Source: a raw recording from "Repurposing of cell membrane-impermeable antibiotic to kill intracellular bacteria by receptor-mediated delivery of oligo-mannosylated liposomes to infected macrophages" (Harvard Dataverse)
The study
The authors test liposomes, with or without oligomeric mannose on their surface, as carriers of gentamicin to macrophages. Tg(mpeg1:Gal4-FF);Tg(UAS-E1b:nfsB.mCherry) zebrafish larvae received 1 nL of liposomes in the hindbrain ventricle at about 48 h post-fertilisation.

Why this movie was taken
It is one of seven larvae filmed to compare three given control liposomes with four given mannosylated ones; this is fish 3, control (no surface sugar). No infection is described. Head and yolk region, live, in agarose with tricaine and PTU, Leica M205FA stereomicroscope. Magenta: mCherry macrophages. Green: DiD (liposomes). Both have background haze, and diffuse ventricle DiD glow also appears in magenta (inferred bleed-through), so white alone does not prove uptake. 144 frames, 10 min apart, 0 to 23 h 50 min; first frame 1 h 20 min (archive) or 120 min (paper) after injection; the paper analysed 18 h. 2.58 µm per pixel. Each frame is the best-focus plane of 10 over 486 µm, so cells may blur or vanish through focus alone. Inferred artefacts common to all seven: slight shift at 5 h 20 min, progressive blur from about 18 h, jump and refocus at about 22 h 40 min. Black borders are from alignment (inferred). Fixed contrast; no bleaching correction.

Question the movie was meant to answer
Where are the DiD signal and the macrophages over time, and do they coincide?

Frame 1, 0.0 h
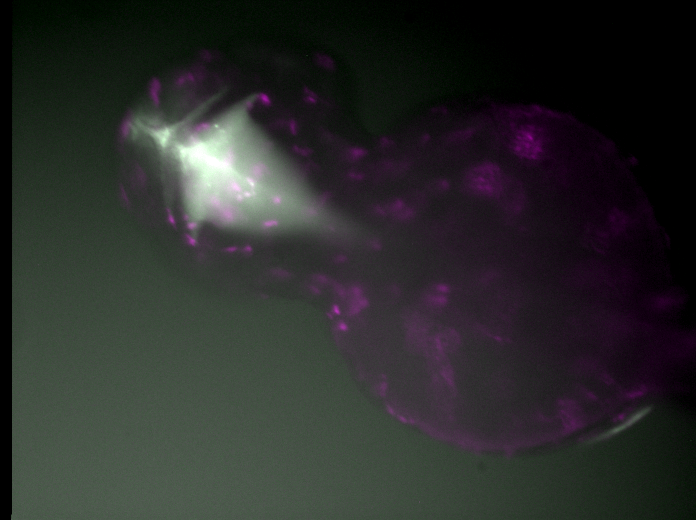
The hindbrain ventricle of this roughly two-day-old larva is a fluid-filled brain cavity, lined by neuroepithelium and roofed by a thin sheet, and it now serves as the reservoir for injected liposomes. DiD in the liposome membranes fills its broad diamond, out to the lateral corners and tapering toward the trunk, with finer extensions forward that probably follow connected midbrain spaces. Most of the cargo therefore still looks dispersed in ventricular fluid one to two hours after injection.

The mCherry macrophages patrol tissue, engulfing particles and debris. They are scattered over the head and yolk, with some at the ventricle's margins and others overlying or inside it; this projection-like view cannot separate those depths. Gal4-UAS expression can be patchy, so unlabelled macrophages may also be present.

In other work, macrophage mannose receptors bind mannose-rich surfaces and promote uptake (PMC6384580). These control liposomes lack that ligand, so the fish probes baseline capture, through routes such as scavenger receptors or nonspecific phagocytosis. A few compact DiD-bright spots near the ventricle's centre carry more mCherry than DiD bleed-through gives elsewhere, so they could be early uptake, but liposome clumps beside or beneath cells would look similar. Spots that later travel with macrophages, away from the reservoir, would be stronger evidence.

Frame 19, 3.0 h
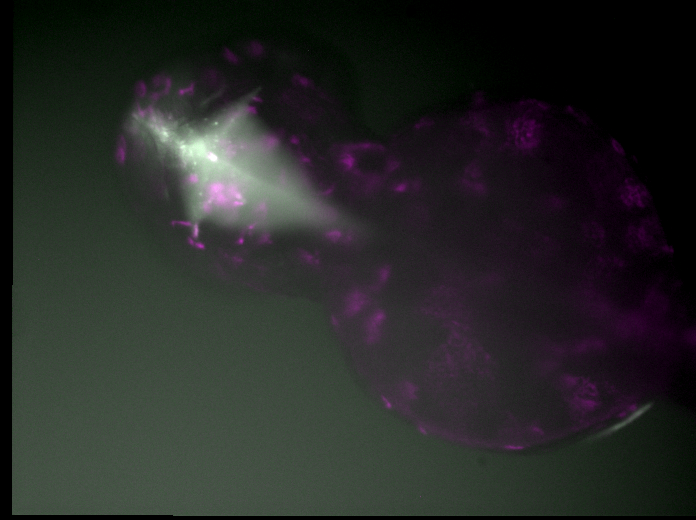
Macrophages are probably already moving cargo within the reservoir. A compact body carrying both mCherry and DiD slides along the hindbrain ventricle's midline toward its front, about 90 µm between 0.3 and 1.5 h (roughly 1.2 µm per minute), then settles near the front until 3 h. Its mCherry exceeds what bleed-through from its DiD would give, so a crawling macrophage with swallowed or bound liposomes fits better than a bare clump, although slow fluid movement could carry a clump stuck to a cell.

Over one lateral half, mCherry cells form a brighter, blurred group by about 1 to 1.5 h, with DiD-bright spots at its trunkward side. Recruitment by the cargo or by injection injury would fit, but so would ordinary patrolling or a focus change, and their depth is unresolved. Macrophages at the nearby lateral corner are now stretched and branched, as crawling cells are.

The ventricular DiD glow falls by about a fifth, more than the surrounding haze, while puncta become clearer along the front and toward the midbrain. Liposomes may be clumping, sticking to the lining or entering cells, although bleaching would also expose existing spots. Many puncta lack a distinct mCherry partner, so any capture is partial.

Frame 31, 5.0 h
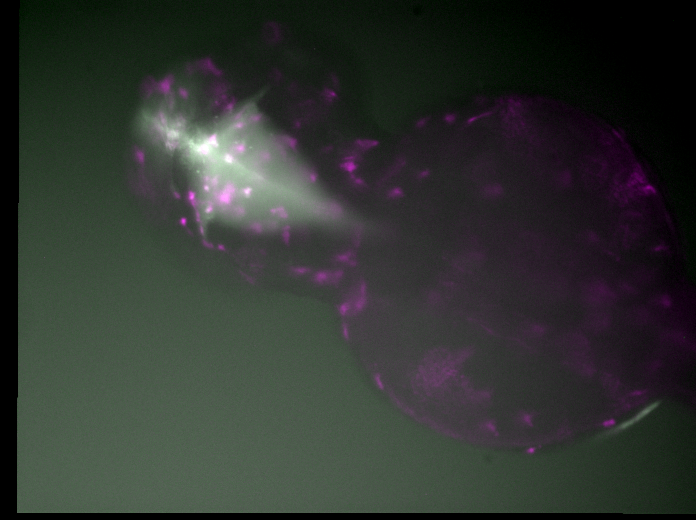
Macrophages now look more engaged with the liposome reservoir. The blurred mCherry group over one lateral half of the ventricle resolves by about 4 h into separate, mostly rounded bodies, and more appear along the front near the midline by 4.3 to 5 h. Focus explains part of this, so their numbers remain uncertain.

The DiD-bright spots that have marked the trunkward side of that group since the start sharpen by about 3.7 to 4 h into one body with two DiD-bright lobes. The lobes keep rearranging while the body stays in nearly the same place to 5 h. It carries at least twice the mCherry that bleed-through from its DiD would give, so a macrophage that has taken up or bound liposomes fits better than a bare clump, though a clump pressed against a cell could look the same. Rounding and slowing are common after phagocytosis.

By contrast, macrophages at the nearby lateral corner stretch along the ventricle's edge with little distinct DiD, as crawling cells would. Much of the cargo remains diffuse, so any control uptake is partial, and no loaded cell has clearly left.

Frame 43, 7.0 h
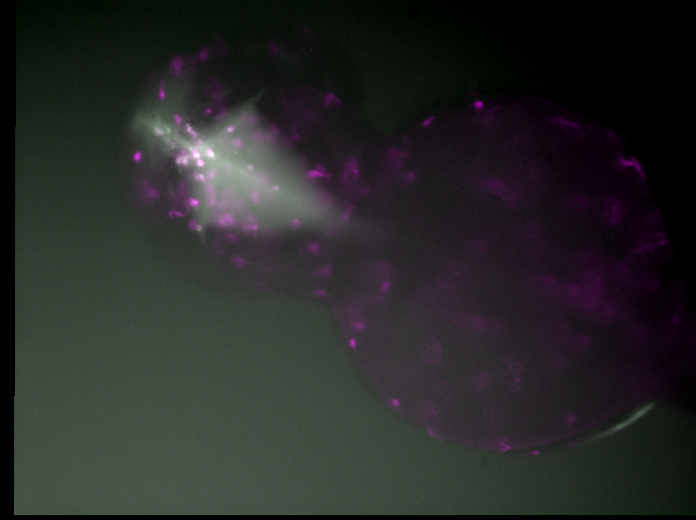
Macrophages and liposome deposits now coincide most clearly at the front of the hindbrain ventricle, near the midline. Bright bodies have built up there since about 5.7 h, and by 7 h they form a compact cluster of separate, rounded bodies, several carrying both mCherry and strong DiD. They stand out above the ventricle's diffuse glow, and most carry more mCherry than DiD bleed-through would give, so binding or uptake by macrophages is more plausible there than bare liposome clumps.

The DiD-bright body over the lateral half leaves it: between 5.3 and 5.8 h it moves about 50 µm to the ventricle's midline, where two double-positive bodies soon separate. One stays near the arrival point and fades from focus; the other moves on some 40 µm toward the trunk and stops by about 6.8 h. This is crawling behaviour, not that of a fixed clump. The mCherry group there becomes sparser and blurrier while cells line the front edge around 6 to 6.3 h; some may have crawled there, but their paths cannot be followed.

The reservoir keeps its outline and much of its diffuse DiD, while macrophages over the yolk lack distinct DiD, so there is no clear export of cargo. The modest dimming includes the background and need not mean clearance.

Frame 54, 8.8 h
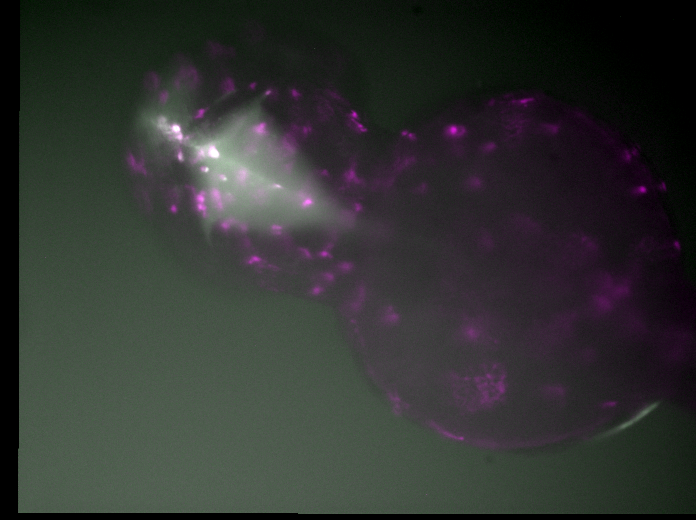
The cargo near the front of the hindbrain ventricle is becoming concentrated in fewer, brighter bodies that carry both mCherry and DiD. The loose midline cluster has condensed by about 8 h into a compact, lobed focus that persists to 8.8 h. A second focus brightens over the same period farther forward, toward the midbrain, where fine DiD deposits lay before. Macrophages gathering up local deposits and packing together would fit both, as would liposome clumps lying among macrophages, but arrival of loaded cells from the first focus cannot be traced.

Uptake remains uneven: macrophages along the front edge, at a lateral corner and over the rear of the ventricle stay mCherry-dominated despite the nearby or underlying pool. Contact with the reservoir area alone therefore does not make a cell look loaded. The double-positive body that had moved trunkward along the ventricle's midline now stays within about 10 µm of one spot. Its mCherry is about twice what DiD bleed-through would give, so it looks more like a macrophage pausing with its cargo than a stuck clump. Diffuse cargo persists, and no DiD-bright cell is evident on the yolk.

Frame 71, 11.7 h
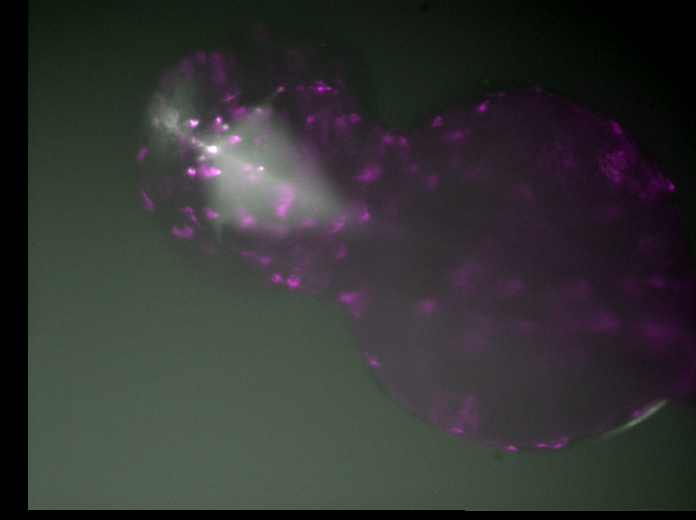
Macrophages now look like mobile carriers of some of the cargo, which strengthens the uptake reading. The DiD-bright focus toward the midbrain loosens from about 9.3 h, and by 9.8 h separate bodies carrying both mCherry and DiD, some elongated, lie ahead of the hindbrain ventricle. By 11.7 h such bodies sit on both sides of the front midline. Rearranging, shape-changing bodies suit crawling, loaded cells better than a stuck clump, although these paths cannot be followed and focus shifts contribute. One DiD-rich spot sits beside, rather than within, an mCherry body and may be extracellular or in an unlabelled macrophage.

The clearest traveller is the double-positive body that had paused along the ventricle's midline. From about 9.5 h it moves back toward the front, with short reversals, some 75 µm by 11.7 h. Pausing, then reversing direction, is what a crawling macrophage does and a settled clump does not.

The midline focus persists at the ventricle's front, but is smaller by 11.7 h, so cells may be leaving it. Many nearby macrophages remain mCherry-dominated, diffuse DiD still outlines the reservoir, and none is distinct in yolk macrophages: redistribution looks local.

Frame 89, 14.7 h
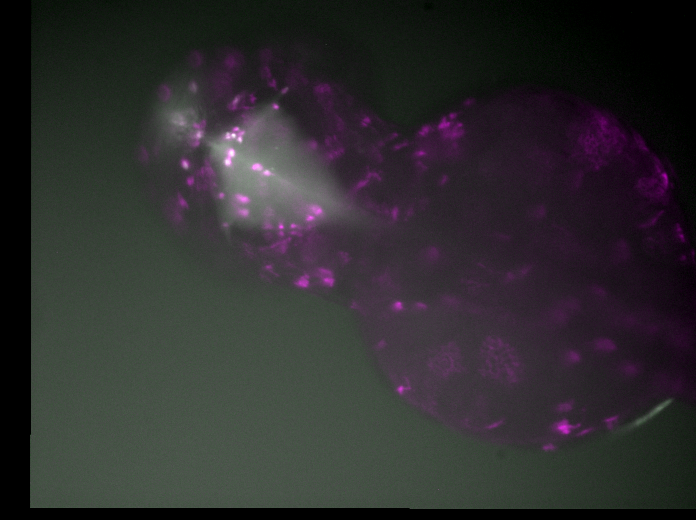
DiD-positive macrophages, or macrophages with liposomes stuck to them, now appear to be redistributing back over the front of the reservoir, so the earlier local spread was not simply forward export. The cluster at the front midline breaks up. By 14.7 h, discrete bodies carrying mCherry and varying DiD lie just behind it and farther along the ventricle's midline, while distinct bodies toward the midbrain are fewer and blurrier.

The bodies behave differently. One double-positive body moves trunkward along the midline, about 50 µm between 13.8 and 14.7 h, elongating as it goes; this is the pace and shape of a crawling macrophage carrying cargo. Another, strongly DiD-positive, stays just behind the front from about 12.7 to 14.2 h, and two occupy its place by 14.7 h; a settled phagocyte or a liposome clump beside cells could do this. Along the adjacent front edge, elongated bodies at 14.2 h give way to small rounded ones, as expected if crawling cells retract, although replacement or focus change is possible.

Macrophages along the lateral edge remain mCherry-dominated. Yolk macrophages, including broad, speckled mCherry patches that may be spread or defocused cells, lack distinct DiD. The diffuse reservoir persists, so control uptake still looks incomplete and local.

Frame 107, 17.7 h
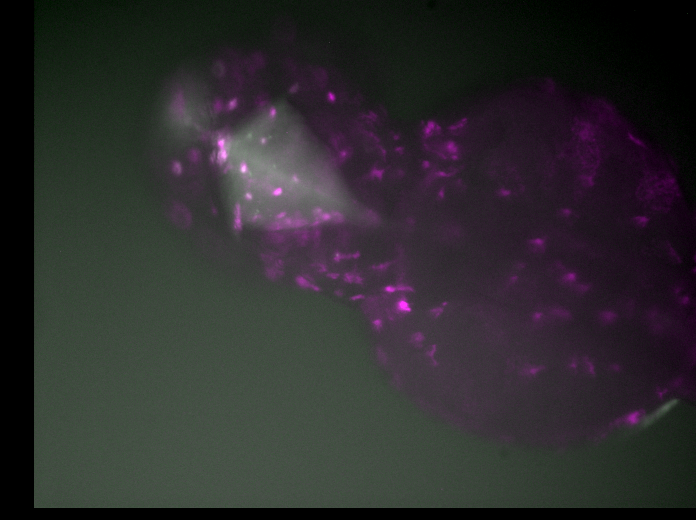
DiD-positive bodies regroup at the front midline of the hindbrain ventricle, so the dispersal seen at 14.7 h was temporary. They lie scattered behind the front at 15.7 h, then a compact focus carrying mCherry and DiD forms by 16.7 h, is strongest near 17.2 h, and spreads along the edge by 17.7 h. Loaded macrophages repeatedly meeting and parting would fit, though paths between frames are unresolved and new arrivals are possible.

Small DiD puncta without distinct mCherry also dot the reservoir, probably liposome clumps or cargo in unlabelled cells. For their DiD, they show about a third or less of the mCherry seen in the double-positive bodies, so bleed-through alone cannot make those bodies; each must include a macrophage or lie against one.

At one lateral corner, an mCherry-dominated body persists from 16.2 h and stretches along the ventricle's edge. Yolk macrophages sharpen into discrete cells, still without distinct DiD; two speckled patches there vanish within half an hour, favouring defocus over spreading. Much cargo remains diffuse, so capture is still incomplete.

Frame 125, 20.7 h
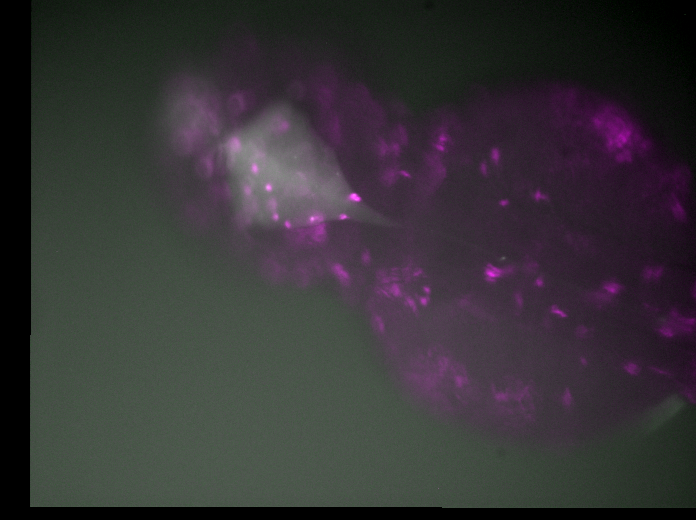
Macrophages keep rearranging around the liposome reservoir, but this interval weakens rather than strengthens the case for export of cargo. The double-positive group at the front midline persists to about 19.7 h, then only faint bodies remain. Cells may have left, but the head is also blurring, and the hollow, ring-like bodies nearby are probably defocused cells, so loss or clearance cannot be inferred.

Near the trunkward taper, a bright, mCherry-rich body stands out by 19.2 h, and from 20 to 20.2 h it is one of a pair at the lateral border. The two part, then lie in contact again at 20.7 h, as macrophages meeting on the lining would; distinct DiD above the underlying glow is scarce in them, so these cells do not look loaded. Small rounded bodies along the opposite lateral edge are harder to judge.

Macrophages at the head–yolk junction bunch by 18.7 to 19.7 h, then look looser, though focus contributes. A small DiD-channel speck appears beside a yolk macrophage from 20 h; being separate from its mCherry, it could be debris and does not show delivery. Diffuse cargo still fills the reservoir, consistent with incomplete capture.

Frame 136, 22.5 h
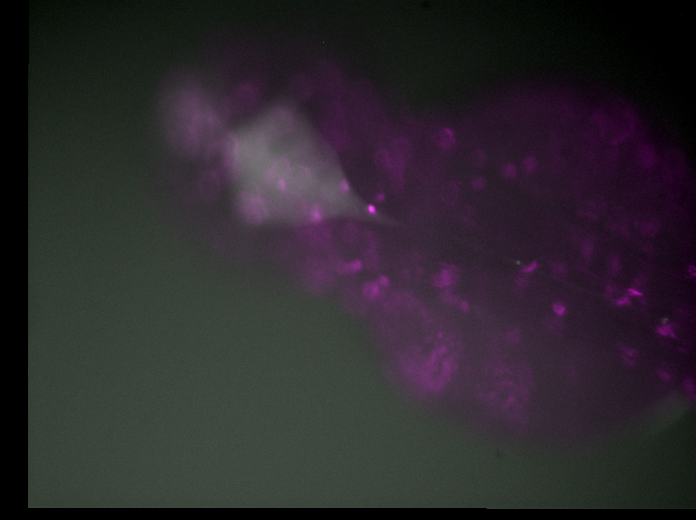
One macrophage now appears to crawl along the lining of the hindbrain ventricle. The touching pair near the trunkward taper separates by 21 h; one cell stays behind, and the other advances along the lateral edge into the taper, about 60 µm by 22.2 h, then changes little. Its consistent direction, while the reservoir keeps its outline, favours migration over focus change or a stuck clump. The cell is sharply focused and bright in mCherry yet shows almost no DiD above the pool, so it does not look like a carrier of cargo.

On the yolk, two stretched macrophages round up, by 21 h and 21.7 h, and stay put for a time, as pausing cells do; others turn spindle-shaped. The DiD-channel speck shifts about 55 µm between 20.7 and 21 h, then hovers while macrophages overlap or abut it. Its shift is too large for the larva's own drift, so it is not fixed in the tissue; a macrophage may have nudged or briefly carried it, but loose debris would fit too. A second faint speck lies beside another macrophage.

Bodies at the ventricle's front fade as the whole head blurs, so their loss says nothing about clearance. Diffuse cargo remains.

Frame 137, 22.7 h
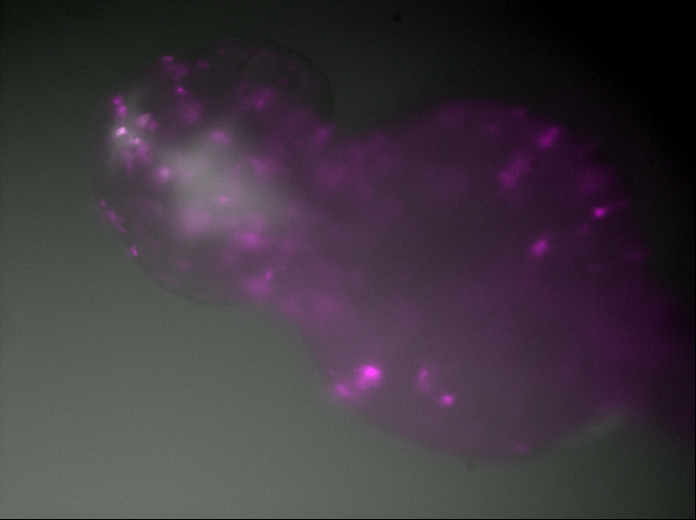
The macrophage system has not been caught in a sudden rearrangement: the larva jumps in the frame and the focus moves to a different depth within one 10-minute step, so cells appearing or vanishing here are not migrating or dying.

The new plane does show where some cargo sits late on. Ahead of the hindbrain ventricle, toward the midbrain, macrophages form a cluster in a local DiD haze. At least two compact bodies carry strong DiD together with about twice the mCherry that bleed-through would give, while immediate neighbours stay mCherry-dominated. That contrast suits uneven uptake or binding, perhaps of liposomes that spread through connected brain ventricles, though clumps lying against cells remain possible. This supports treating the earlier fading of forward bodies as blur rather than clearance; when these bodies arrived is unknown.

Other macrophages lie along the head's outer margin and over the yolk without distinct DiD. The ventricle's glow persists but is defocused, and the cell that crawled into its taper can no longer be identified.

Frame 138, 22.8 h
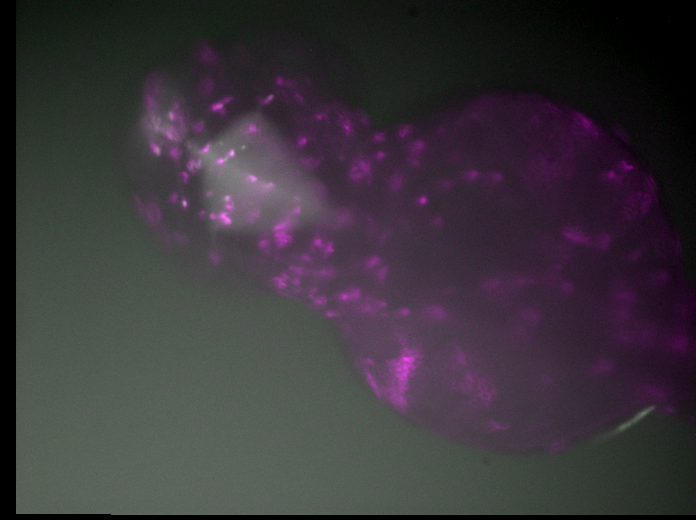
The macrophages have not surged into the hindbrain ventricle within ten minutes. The larva has shifted again and the focus has returned to the ventricle, bringing cells already there back into view.

After nearly a day, the reservoir keeps its sharp outline and diffuse DiD, so the cargo is far from cleared. Macrophages lie at its front tip, just ahead of it and over one lateral half. A few compact bodies combine mCherry with strong DiD, including one just outside the front edge, whereas most are mCherry-dominated and a few small DiD puncta lack distinct mCherry. For the same DiD, the double-positive bodies carry about three times the mCherry of those puncta, so they are not simply bright clumps bleeding through. This mix fits patchy uptake or binding alongside clumped free liposomes. It also shows directly that the front's earlier fading need not mean clearance.

Many macrophages at the head–yolk junction lack distinct DiD, so export remains unsupported. The speckled yolk patch returns with the refocus, again favouring defocus over cell spreading.

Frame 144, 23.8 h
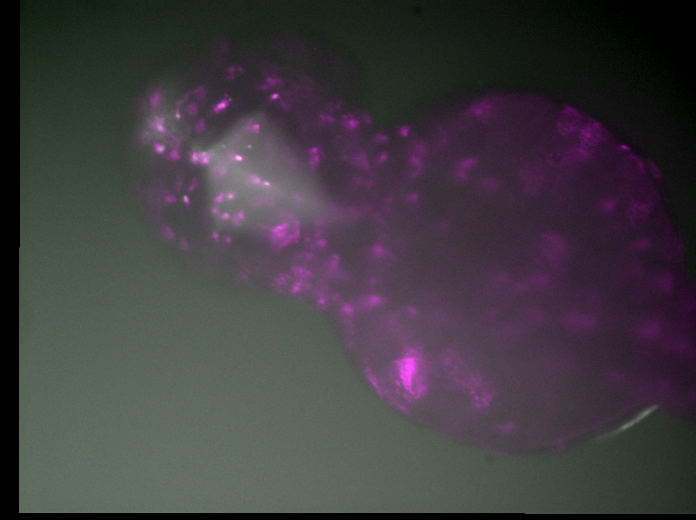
Macrophages over the hindbrain ventricle keep rearranging while some cargo stays put, a contrast that helps separate cells from free liposomes. The packed mCherry group over one lateral half loosens from about 23 h into a loose arc of small, rounded bodies by 23.8 h, as crawling cells parting would. At the front tip, several bodies carrying mCherry and DiD gather by 23 h and remain together. By contrast, a small DiD punctum lacking distinct mCherry hardly moves within the reservoir, as a stuck liposome clump would. The double-positive body just outside the front edge changes shape but keeps its place; its mCherry is well above bleed-through, suggesting a settled, loaded macrophage, although replacement or a clump held against a cell remains possible.

Macrophages at the head–yolk junction blur together from about 23.5 h, probably through focus, and still lack distinct DiD. A day after injection, diffuse DiD still fills the ventricle: these control liposomes show probable but patchy local uptake, with no convincing export. This fish alone cannot show what mannose adds.

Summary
Injected liposomes turn the hindbrain ventricle into a fluid reservoir bordered by patrolling macrophages. At 0 h, DiD fills the ventricle diffusely and extends toward the midbrain. mCherry macrophages lie around and over it, at unresolved depth. Several bodies carrying both signals can be followed along the ventricle's midline: one moves about 90 µm to the front from 0.3 to 1.5 h; another leaves one lateral half at about 5.5 h, splits or separates from a neighbour, pauses toward the trunk from 6.8 to 9.5 h, then returns some 75 µm forward by 11.7 h; a third moves about 50 µm trunkward from 13.8 to 14.7 h. Speeds near 1 µm per minute, pauses and reversals suit crawling, cargo-bearing macrophages. Double-positive bodies cluster at the front midline by 7 h, scatter by 14.7 h, regroup by 16.7 to 17.2 h and are there again at 23 to 23.8 h; paths inside these clusters are unresolved. Between about 21 and 22.2 h, one mCherry-rich cell follows the lining into the trunkward taper with almost no DiD of its own. Fading of bodies from about 18 h is largely blur: refocusing at 22.8 h shows double-positive bodies again. Diffuse DiD, at less than half its starting strength but with its outline intact, remains at 23.8 h. Two other control larvae also dim, and without bleaching correction dimming cannot measure clearance.

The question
The movie answers this partly. DiD remains mainly in the ventricle and spaces toward the midbrain throughout, whereas macrophages occupy head and yolk. The signals coincide in a minority of compact bodies, best seen at 7, 14.7 and 23.8 h. Most of these carry clearly more mCherry than DiD bleed-through gives in bare puncta, and some move, so they are probably macrophages with swallowed or bound liposomes. Neighbouring mCherry-dominated cells and a few DiD puncta without distinct mCherry show that overlap is incomplete. Uptake or surface binding is therefore probable but patchy; unresolved depth and limited sharpness prevent proof of internalisation. No convincing DiD-loaded macrophage reaches the yolk, where a speck from 20 h shifts about 55 µm and is overlapped by cells without being clearly carried. Frames from about 18 to 22.7 h are unreliable for loss. This control alone cannot reveal mannose's effect.

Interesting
First, double-positive bodies travel along the ventricle's midline and recur at its front (7, 17.2 and 23.8 h). The midline could offer a surface to crawl on, and the front could be a site where liposomes settle, an access route or a local wound response. The travel and recurrence are fairly certain, their cause is not. Confocal tracking after liposome, buffer or sham injection, with the puncture site varied, would separate these.

Second, neighbouring macrophages differ strongly in DiD (8.8, 14.7 and 23.8 h). Some may be in the lumen and others outside it, or their phagocytic activity may differ. I am moderately sure of the difference, less so of its meaning. Confocal sections with a lining marker, single-colour bleed-through controls and an acid-sensitive cargo dye could test location and internalisation.

Third, a small DiD punctum without distinct mCherry hardly moves from 23 to 23.8 h. It may be a stuck liposome clump, or cargo in an unlabelled macrophage or lining cell. I slightly favour a clump. A second macrophage marker, a neutrophil marker and a membrane label would distinguish these.

